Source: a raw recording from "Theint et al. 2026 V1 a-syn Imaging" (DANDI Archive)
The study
Lewy body dementias involve alpha-synuclein aggregates in cortical neurons and impaired visual perception. Thy1-jRGECO1a mice were injected in primary visual cortex (V1) with alpha-synuclein pre-formed fibrils, which seed aggregates, or a control solution, then imaged awake through a cranial window over the following months.

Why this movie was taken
It is one of many recordings of spontaneous or visually evoked activity, not chosen for what it shows. Male mouse 122, awake and head-fixed, faces a black screen 7 months after injection; no gratings are shown. Fibril or control treatment is not stated. The plane is in V1, 200 µm deep. Left: jRGECO1a fluorescence, brighter when neurons and their processes fire; it does not report aggregates. Right: dF/F of the same field, 0% (black) to +60% (white), against each pixel's 30th percentile; faint flickering grain is photon noise, and decreases are not shown. Pixels are 1.1 µm, each panel about 0.4 mm wide. The clip is 59.6 s (150 frames, 0.4 s apart), an excerpt of a 3000-frame, 10 Hz recording; each frame averages 4, blurring fast events. Frames are rigidly aligned and smoothed; motion in depth and bleaching are uncorrected.

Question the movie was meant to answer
What spontaneous activity, if any, occurs in this field, where and when?

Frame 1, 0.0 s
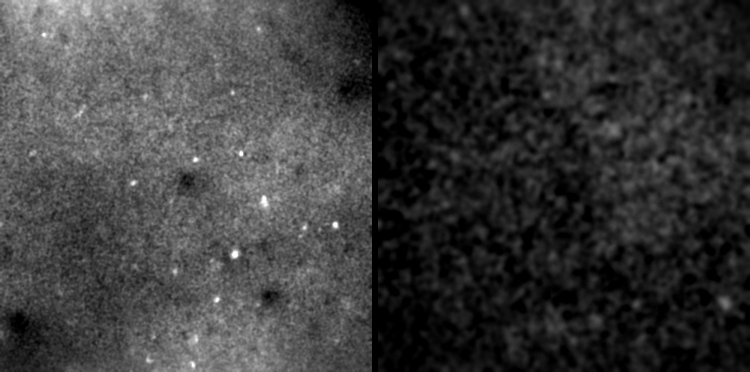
This is a patch of primary visual cortex in an awake mouse, about 200 µm down and probably in layer 2/3. Here pyramidal neurons normally combine thalamic and local cortical input, and they stay active in darkness because recurrent circuits and arousal drive them. When a neuron spikes, calcium enters through voltage-gated channels and binds jRGECO1a, which brightens within tens of milliseconds; in Thy1-jRGECO1a mice it loses half its signal in about 150 ms (PMC6181368). With no gratings shown, the recording asks what the circuit generates by itself. Alpha-synuclein aggregates could alter that activity, but neither they nor the treatment can be read from this image.

The resting indicator signal is mostly a diffuse haze, probably densely interwoven dendrites and axons, with few recognisable cell bodies. In these lines expression is usually stronger in layer 5 than in layer 2/3 (PMC6181368), so part of the haze is probably layer 5 apical dendrites. Rounded dark gaps about 20 µm wide are likely penetrating blood vessels. The small bright puncta are probably indicator accumulated in lysosomes, which occurs in these lines, or autofluorescent lipofuscin; most have no matching dF/F signal, so their brightness is not evidence of firing.

The network looks near baseline. A faint, broad elevation covers part of the neuropil on one side, with two slightly brighter small spots, one within it and one well away. This may be weak shared activity, but no neuron is clearly firing.

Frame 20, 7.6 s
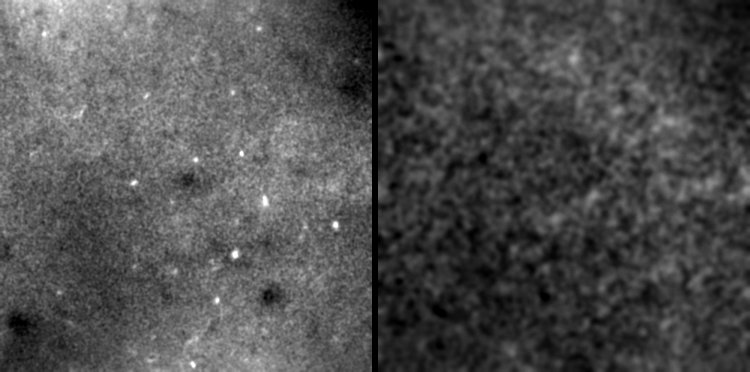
The cortical network fluctuates as a population, with shared calcium signals in the neuropil outweighing those from single neurons. The early elevation spreads across the field, peaks at 1.6 s about 8% above baseline and is gone by 2.8 s. At 3.2 s neuropil in one corner is raised while much of the rest is quiet; at 4.0 s most of the field joins it, still strongest in that corner over about 200 µm, and at 4.4 s everything is below baseline. After a small recovery the field falls again at 6.4 s and reaches about 14% below baseline at 6.8 s. By 7.6 s it has climbed to about 13% above, most strongly on the side away from that corner. Such swings fit groups of axons and dendrites sharing input, a lull, then renewed drive, perhaps linked to arousal, which was not measured.

The steady bright puncta change by only a few percent between the low and the rise. Less light, or a large depth shift, should have altered them too, so calcium is the likelier cause. Cell-sized spots brighten at 1.2, 2.0-2.4 and 7.2-7.6 s; the last may be a neuron or dendrite firing briefly.

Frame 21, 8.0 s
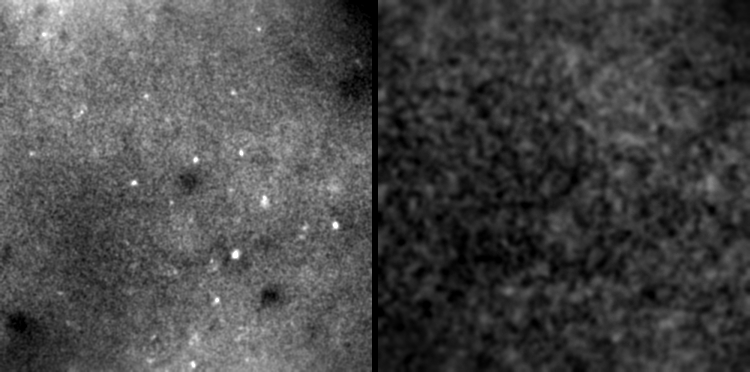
The shared neuropil rise persists and is only beginning to subside. The field still averages about 11% above baseline, against 13% one frame earlier, and remains strongest over the same side, where a patch roughly 100-150 µm across stands out. The small brighter spots within the rise fade or lose their shape, so none behaves like a neuron with a sustained response.

Because jRGECO1a in these mice loses half its signal in about 150 ms, a rise this well maintained over 0.4 s probably means that local axons and dendrites are still being driven. Most bright puncta hold their place and brightness, so a large change in depth or light collection is unlikely, although slight movement cannot be excluded.

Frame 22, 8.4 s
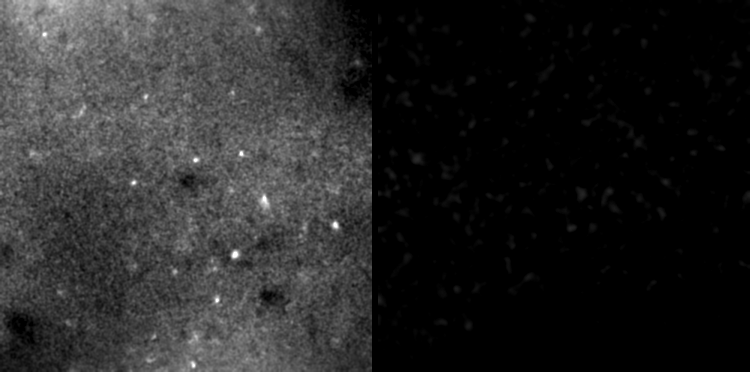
The local population drops into a brief lull within 0.4 s, probably because shared synaptic drive has stopped. The neuropil goes from about 11% above baseline to about 5% below, the patch that led the rise is gone, and only scattered grain remains, with no neuron still active. Since that baseline includes ordinary ongoing firing, a pause can take the neuropil below it, as at 6.8 s.

Calcium clearance can account for this speed: with a half-decay near 150 ms, only about one-sixth of the signal would survive 0.4 s. A punctum looks slightly drawn out, so the brain may have moved a little, but the puncta as a group keep their brightness. Loss of focus or dimmer light is therefore unlikely to explain a fall of this size.

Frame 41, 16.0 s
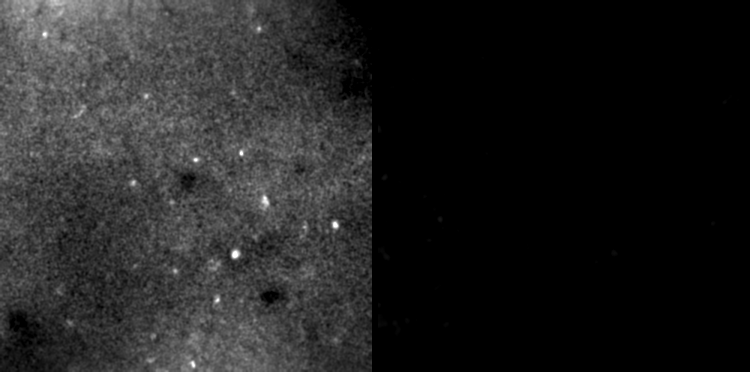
The local neuropil keeps swinging over seconds, ending about 12% below baseline, deeper than at 8.4 s. A faint, nearly field-wide rise peaks at 10.0 s and is nearly gone by 10.4 s. At 12.0 s most of the field is close to baseline while three cell-sized spots stand out along one edge, about 20-25% above their surroundings; all were already brightening at 11.6 s, and they have faded by 13.6 s. Their appearance in the raw fluorescence and their duration of about a second or less fit short bursts in cell bodies or dendrites.

By 13.6 s roughly two-thirds of the field has risen, while the corner that led at 4.0 s sits at or below baseline across a border about 50 µm wide. Locally shared input explains such a step better than tissue tilt, which should give a gradual slope. The corner has joined by 14.0 s, and the rise then weakens unevenly.

At 15.6-16.0 s almost everything falls below baseline. The bright puncta and the contrast of the probable vessels barely change, so a pause in shared drive is likelier than depth movement or more absorption by blood.

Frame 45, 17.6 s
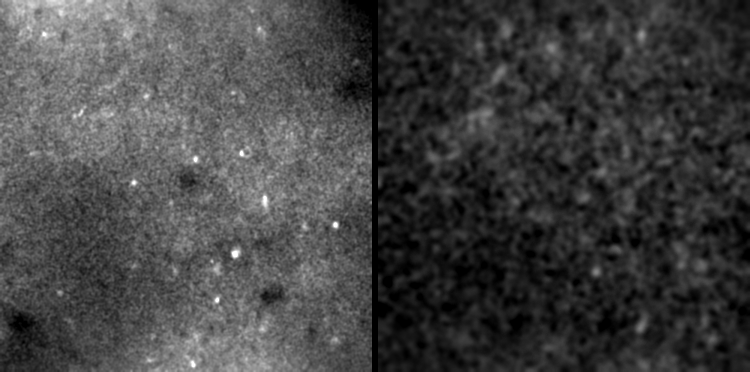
The local neuropil climbs out of the 16.0 s low, probably as shared synaptic drive returns to its axons and dendrites. Recovery is slight until 16.8 s, then most of the field brightens together, reaching about 7% above baseline at 17.2 s and 9% at 17.6 s. Most puncta hold their positions and brightness, so renewed activity is the likeliest cause.

By 17.6 s the rise is strongest across one half of the field, where several small or elongated spots begin to stand out and could be cell bodies or dendrites starting to fire. A small ring beside one punctum is too faint to interpret.

Near one corner, a roughly cell-sized spot brightens at 16.4-16.8 s while most of the neuropil is still low. It lies where one of the spots appeared at 12.0 s, which suggests the same cell or dendrite becoming active again. It is hard to separate from the rising neuropil by 17.2 s.

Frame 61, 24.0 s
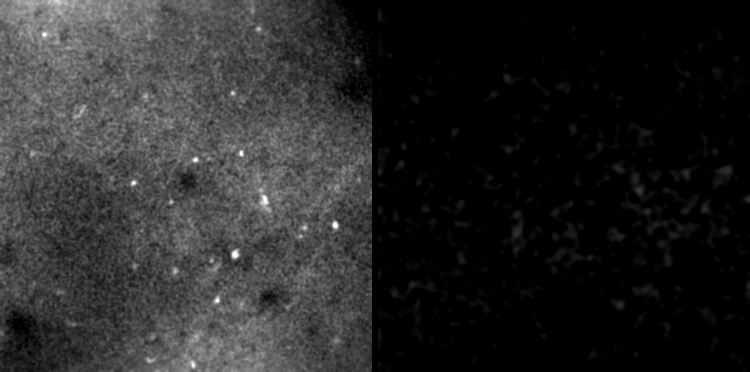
A group of neurons fires together on top of the shared neuropil rise. At 18.0 s about ten cell-sized spots brighten across some 280 µm of one half of the field, and most fade within 0.8 s. The two strongest peak at 18.4 s, about 70% and 65% above their own baselines while the neuropil around them is only 2-8% up. The stronger is a ring roughly 10 µm across, as expected of a cell body with indicator excluded from its nucleus. A faint ring remains there when it is quiet, so the cell is in focus and calcium, not movement into view, brightened it. It is still about 40% up at 19.2 s, so it probably fired for more than a second.

The group is quiet by 20.0 s, while one corner of the neuropil stays raised. That corner then leads the largest rise yet: at 21.2 s the field averages about 14% above baseline and the corner about 20%, while a probable vessel inside it stays dark. A second ring-shaped cell body brightens there at 21.2-21.6, 22.4 and 23.6 s, standing out even when its surroundings are near baseline, as repeated bursts would. The neuropil falls at 22.0 s, recovers weakly at 23.6 s and is mostly below baseline at 24.0 s.

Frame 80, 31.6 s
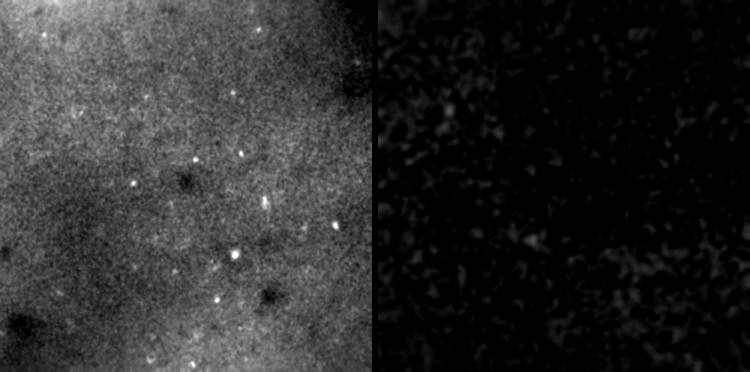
The local neuropil goes through three rounds of shared rise and fall, probably as common synaptic drive returns and wanes. One side is raised by 24.8-25.2 s and most of the field by 26.8 s; it drops below baseline at 27.6-28.0 s, rises by 28.8 s, drops again at 29.2-29.6 s, and recovers at 30.4 s before subsiding by 31.2 s. The irregular spacing fits fluctuating arousal better than a steady rhythm.

Some neuropil follows its own timing. A patch under 100 µm across is slightly raised at 25.2 s and clearer at 26.4 s, with a small spot within it at 25.6-26.4 s, suggesting local processes that remain active. The corner that fell silent at 13.6 s stays raised at 27.2 s as the rest falls, yet is left out of the 28.8 s rise, so it probably receives partly separate input.

At 30.4 s a spot roughly 10 µm across rises about 44% above its baseline while its surroundings are 11% up, and it is half as strong at 30.8 s, a good sign of a cell body or dendrite firing briefly. A weak spot at 31.6 s lies beside a thin process, so slight movement may explain that one.

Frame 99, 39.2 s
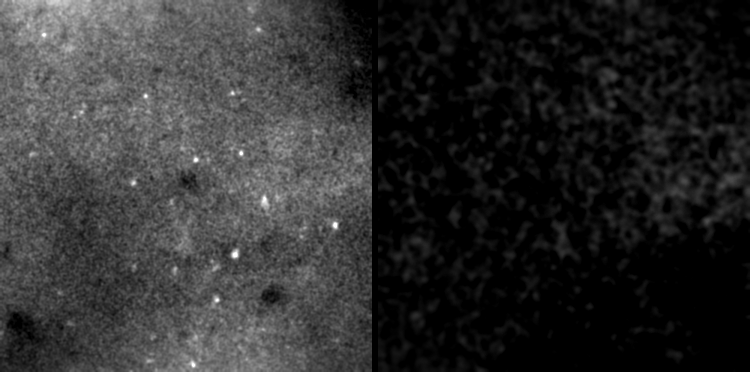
A probable neuron fires again at the site active at 30.4 s: at 33.2 s a roughly 10 µm spot there rises almost 60% above its own baseline, against 10% for the surrounding neuropil, then fades over about a second. Recurrence at the same place, well above the surrounding neuropil, makes firing the likeliest cause.

The local neuropil meanwhile passes through two larger shared rises, probably as common synaptic drive waxes and wanes. Most of the field is elevated at 32.8-33.6 s and weakens by 34.0 s, with one corner most persistent. After smaller fluctuations it falls about 10% below baseline at 36.4 s. Bright puncta keep their brightness in that low, so reduced drive is likelier than a depth shift or more absorption by blood.

At 37.6-38.0 s most neuropil rises again, least in that same corner. At 38.4-39.2 s the corner is clearly below baseline and meets neuropil near or above baseline across a border about 50 µm wide, in the position seen at 13.6 and 28.8 s. Different local input could cause this; a shadow from an overlying vessel cannot be excluded. A weak cell-sized spot at 38.0 s does not persist.

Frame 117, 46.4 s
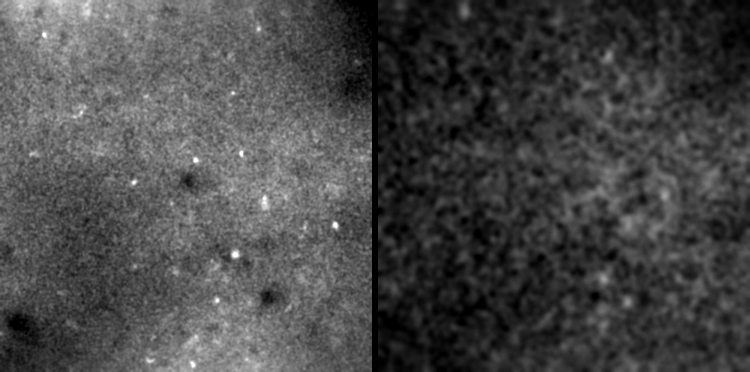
The neuropil in one corner repeatedly drops out of and rejoins the wider population, probably because its axons and dendrites share input that differs from their neighbours'. The silent corner leads at 40.4 s, joins a field-wide rise at 41.2 s, drops to baseline at 41.6 s while adjacent neuropil stays raised, refills at 42.0 s and is low again at 42.4-42.8 s. Reversals within 0.4 s are too fast for vessel widening and fit changing calcium, though a moving shadow cannot be excluded. A nearly field-wide rise at 44.0 s ends in a low at 44.4 s, and at 45.2 s only the side opposite the corner is weakly raised.

At 44.0 s a cell-sized spot beside a probable vessel stands out by over 30% in raw fluorescence as well as dF/F, so it may be a firing cell body, but it is gone by 44.4 s. Another spot flashes for one frame at 46.0 s within the half of the field that is rising.

By 46.4 s the field averages about 10% above baseline, most strongly on the side that had just been low, with several faint spots. Most bright puncta hold, so renewed shared drive is the likelier cause.

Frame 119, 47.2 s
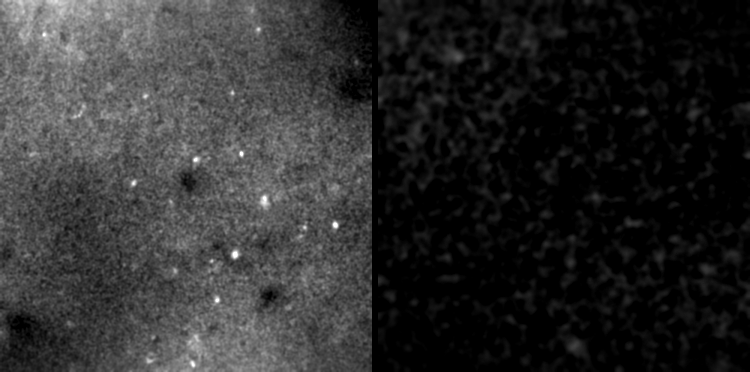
The local neuropil falls from its latest rise to near baseline within 0.8 s, probably because a burst of shared synaptic drive has ended. At 46.8 s the rise has roughly halved and lost its centre, leaving faint signal across much of the field. By 47.2 s most neuropil is at or just below baseline, including the side that had risen most, and only the opposite corner stays weakly raised. Calcium clearance in these mice is fast enough for this, and the bright puncta as a group keep their brightness, so neither a depth shift nor dimmer light is needed to explain it.

The spots seen at 46.4 s do not persist. Two soft spots at 47.2 s are faint and lie near small dark gaps, so they are weak candidates for firing neurons.

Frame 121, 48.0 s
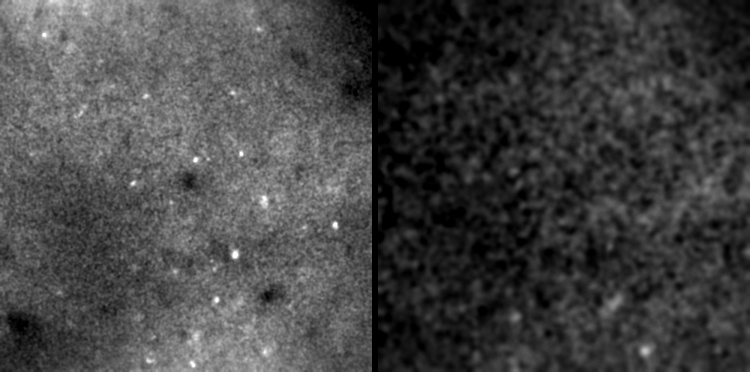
The local neuropil rebounds from near baseline to about 7% above it within 0.4 s, probably as shared synaptic drive returns to one part of the patch before the rest. At 47.6 s the rise is strongest in the corner opposite the one that had stayed weakly raised; by 48.0 s it extends across most of that side, while the formerly raised corner is among the lowest areas. A spreading wave of activity could do this, but two steps cannot establish one.

Near the first-raised corner, a roughly 10 µm spot absent at 47.2 s reaches about 45% above its baseline in raw fluorescence, against 12-14% around it, and holds through 48.0 s. It is probably a firing cell body or dendrite. A nearby elongated spot, about 25 µm long, sharpens by 48.0 s and may be an active dendrite, though it lies close to a probable vessel.

Most bright puncta hold position, so movement is unlikely to explain the rebound, though slight tilt cannot be excluded.

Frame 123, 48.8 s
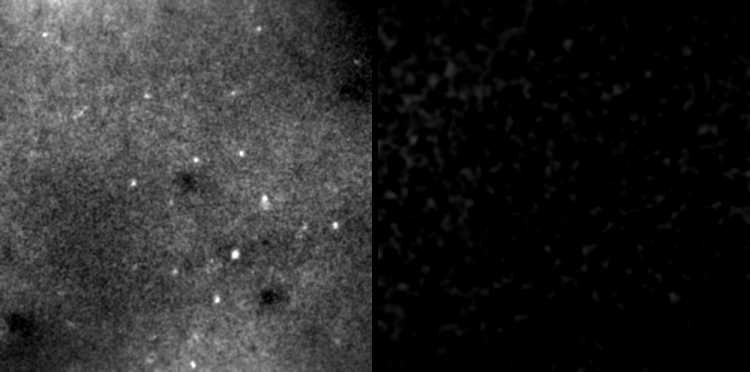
The local neuropil ends its rebound and falls into another low within 0.8 s, probably as shared synaptic drive lapses. By 48.4 s one side is at or below baseline, while a patch on the opposite side stays weakly raised. By 48.8 s that patch is gone, the field averages about 4% below baseline, and only the side that fell first shows faint signal. The remaining signal thus returns to the area left raised at 47.2 s. Two groups of inputs taking turns could do this, as could a travelling wave; tissue tilting back and forth cannot be excluded, but most bright puncta hold position, so any shift is small.

The roughly 10 µm spot has faded in dF/F and raw fluorescence by 48.4 s. A brief burst in one cell or dendrite could end this fast, since half the indicator's signal is lost in about 150 ms. The elongated spot thins, then vanishes.

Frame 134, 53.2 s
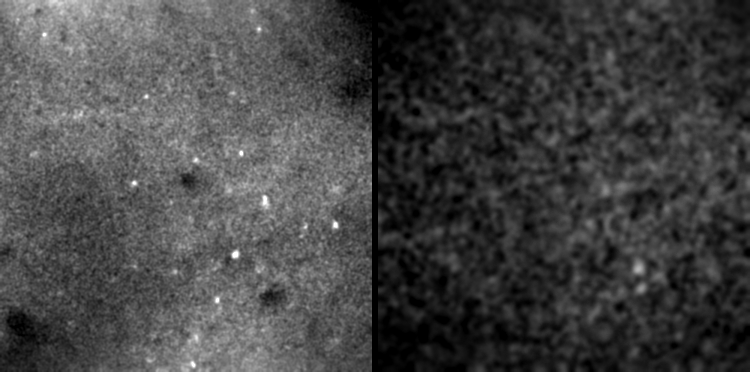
The local neuropil recovers from its low in stages, probably as shared synaptic drive returns unevenly to its axons and dendrites. Weak signal reappears by 49.6 s, spreads by 50.0-50.4 s while one corner stays near baseline, and falters at 50.8-51.2 s. It favours one side at 51.6 s, then the opposite side as the rise broadens at 52.0-52.4 s. By 53.2 s nearly the whole field is elevated, about 9% on average, including the late corner. This halting build-up is slower than the 0.4 s rebound after 47.2 s.

Single cells contribute more locally. The ring-shaped cell that fired at 18.4 s brightens again at 51.6-52.0 s, to about 25% above its baseline with quiet neuropil around it, and the cell seen at 30.4 and 33.2 s does so at 49.6 s. At 52.8 s a short streak appears, probably a dendrite or axon, and near it a roughly 10 µm spot rises about 40% above its surroundings and is still visible at 53.2 s, so it is probably a firing cell body or dendrite. A second spot at 53.2 s borders a probable vessel and is less secure.

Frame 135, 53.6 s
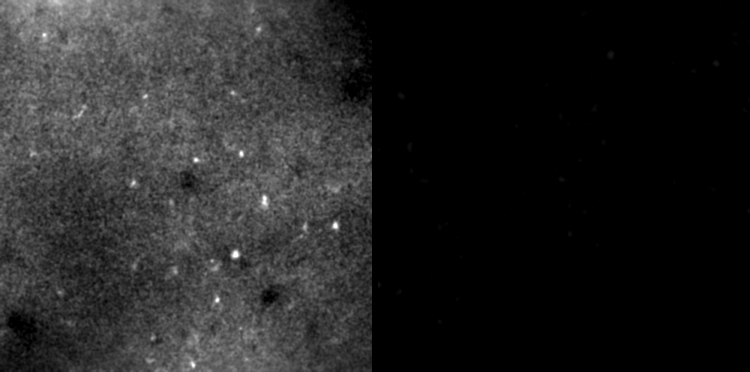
The local neuropil loses its shared rise within 0.4 s, probably because synaptic drive to the whole patch stops almost at once. The field averaged about 9% above baseline at 53.2 s; now it is about 10% below, almost uniformly, leaving only faint specks. With a half-decay near 150 ms, jRGECO1a in these mice can lose most of its signal between frames, so a sudden pause can produce a fall this large once ordinary background firing also stops.

A short process looks sharper and a punctum slightly different, so the brain may have moved a little. However, the bright puncta keep their brightness through the collapse. Dimmer light would have dimmed them in proportion and loss of focus would have blurred them, so neither is likely to be the main cause. The two spots seen at 53.2 s vanish too, as expected if those cells also stop firing.

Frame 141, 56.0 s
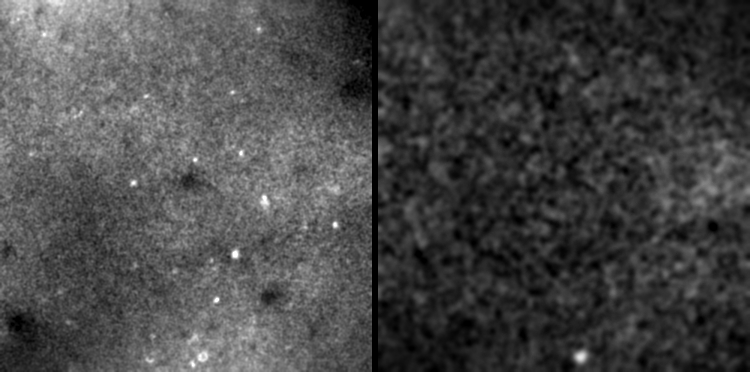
The local neuropil goes through two shared rises, and the ring-shaped cell body last active at 21.2-23.6 s fires in both. The first rise, at 54.4 s, is strongest in one corner and collapses by 54.8 s. After a near-silent field at 55.2 s, with faint signal only in the opposite corner, most neuropil recovers by 55.6 s. A patch roughly 100 µm across then strengthens by 56.0 s, possibly from processes sharing local input.

The cell reaches about 50% above its own baseline at 54.4 s while its surroundings are 11% up. It still stands 20% up when they fall below baseline at 54.8 s, is absent at 55.2 and 55.6 s, and returns to almost 60% at 56.0 s, as a ring about 10 µm across with indicator excluded from the nucleus. Its absence during the 55.6 s rise rules out simple field-wide brightening. A faint ring lies there even when it is silent, and most puncta hold position, so movement into focus is an unlikely explanation. It is among the clearest firing neurons in the field.

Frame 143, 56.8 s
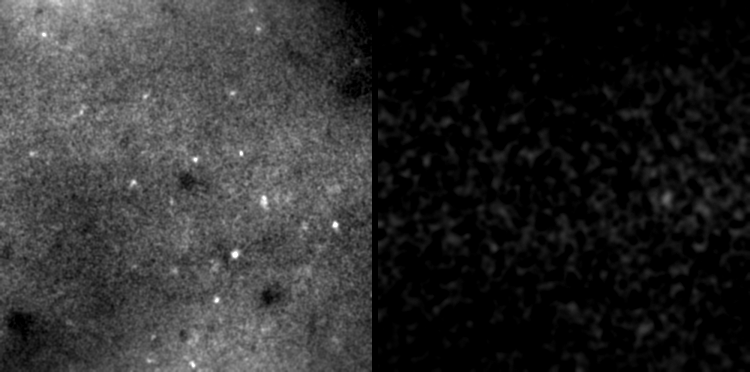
The local neuropil loses its shared rise over 0.8 s, probably as synaptic drive wanes in one part of the patch before another. At 56.4 s the neuropil around the ring-shaped cell has already dropped to baseline, while the patch roughly 100 µm across stays raised, as expected if its processes share local input. By 56.8 s the patch is gone and the field averages slightly below baseline.

The cell dims from almost 60% to about 25% above its baseline at 56.4 s, still a faint ring in quiet surroundings, then is no longer distinct by 56.8 s. That stepwise loss is what calcium clearance after a brief burst should look like, and it supports firing.

A weak, roughly 10 µm spot remains near the former patch at 56.8 s, with only a faint raw counterpart, too little to call a firing neuron. A small dark gap opens elsewhere without an obvious cause.

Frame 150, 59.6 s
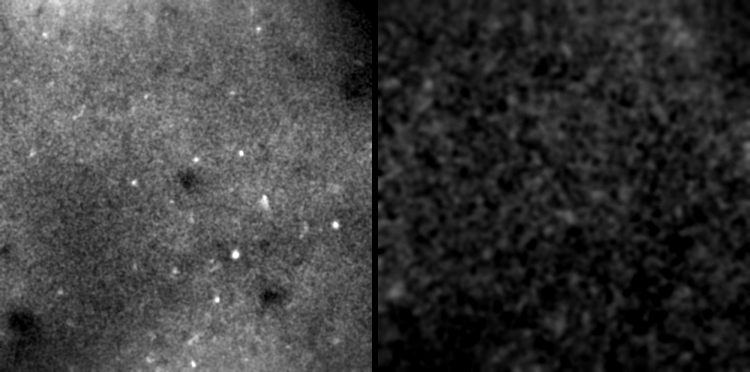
The local neuropil makes one more uneven recovery, probably as shared synaptic drive returns to one region first. The field is still just below baseline at 57.2 s; by 57.6 s neuropil in one corner has risen about 15% while the opposite side stays near baseline. The border is about 50 µm wide and lies where this corner separated at 13.6, 28.8 and 38.8 s, so it probably marks a group of processes with its own input. By 58.0-58.4 s a weaker rise covers the field; by 59.2 s the leading corner has fallen close to baseline, and at 59.6 s it stays lowest in a faint, broad recovery. Most puncta hold position, so tilt is a weaker explanation.

A roughly 10 µm spot brightens at 58.0 s, peaks at 58.4 s about 50% above its baseline against 17% around it, and still stands out at 59.2 s when its surroundings are only 4% up, then fades. It is a strong candidate for a firing cell body or dendrite. A second spot is weaker: it borders a probable vessel whose opposite edge also brightens, so vessel movement may explain it.

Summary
In V1, axons and dendrites share synaptic input even in darkness. When they fire, calcium entry brightens jRGECO1a, which in these mice loses half its signal in about 150 ms (PMC6181368). Here the neuropil rose and fell irregularly throughout the minute, by up to about 14% either side of baseline. The largest broad rises came at 7.6, 21.2, 41.2, 46.4, 53.2 and 56.0 s, and the deepest lows at 6.8, 16.0, 36.4, 53.6 and 54.8 s. Some swings were regional: one corner repeatedly led (4.0, 21.2, 54.4, 57.6 s) or dropped out (13.6, 28.8, 38.4-39.2 s) along the same border. Single cells also fired. At 18.0 s about ten cell-sized spots brightened together, two of them reaching 65-70% at 18.4 s; other local transients came at 21.2-23.6, 30.4, 33.2, 47.6-48.0, 52.8, 54.4-56.4 and 58.0-59.2 s. The steady bright puncta did not follow the field-wide swings, although uniformly dimmer light would have dimmed them in proportion and a large depth shift would have changed them. Most of the swings are therefore probably calcium activity, with slight movement as a minor contributor.

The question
Yes, spontaneous activity occurs. It has two forms: weak, shared, irregular neuropil fluctuations through the whole minute, sometimes confined to a side or a patch of 100-200 µm; and sparse, brief firing of individual cells. The clearest neurons are two ring-shaped cell bodies. One is active at 18.0-19.2 s and weakly at 51.6-52.0 s, the other at 21.2-23.6 and 54.4-56.4 s; both leave a faint ring in place when silent. A spot active at 30.4, 33.2 and, weakly, 49.6 s is next. The 18.0 s event is the one clear case of many cells firing together. Spots on vessel edges are less secure. Without a calcium-insensitive reference some motion cannot be ruled out, arousal was not measured, and treatment effects cannot be judged.

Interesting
1. About ten cell-sized spots, spread over some 280 µm, brighten together at 18.0 s on an ordinary neuropil rise; no other moment recruits so many. It could be a recurrent ensemble, an arousal or movement event, or abnormal synchrony. Confidence that cells were co-active is high, in the cause low. The full 5-minute recording, with pupil and running, would show whether the same group recurs.

2. One corner separates from the rest along a border about 50 µm wide, in the same place each time, sometimes raised and sometimes low. In other recordings V1 neuropil stays highly correlated over 200 µm (PMC5519560), so a repeated split within 0.4 mm is notable. It may mark a retinotopic or areal boundary, or axons from another source; a vessel shadow is less likely but not excluded. Confidence in the border is high, in its meaning low. Retinotopic mapping and a reference fluorophore would test it.

3. Many bright puncta persist while few cell bodies are recognisable. Indicator accumulates in lysosomes in these lines, and layer 5 expression is typically higher than layer 2/3 (PMC6181368), so both may be ordinary, though lipofuscin or cell loss could add. Confidence is high that most puncta are not activity signals, low about the sparse cells. Spectral imaging, LAMP1 and neuronal staining, and control mice would help.

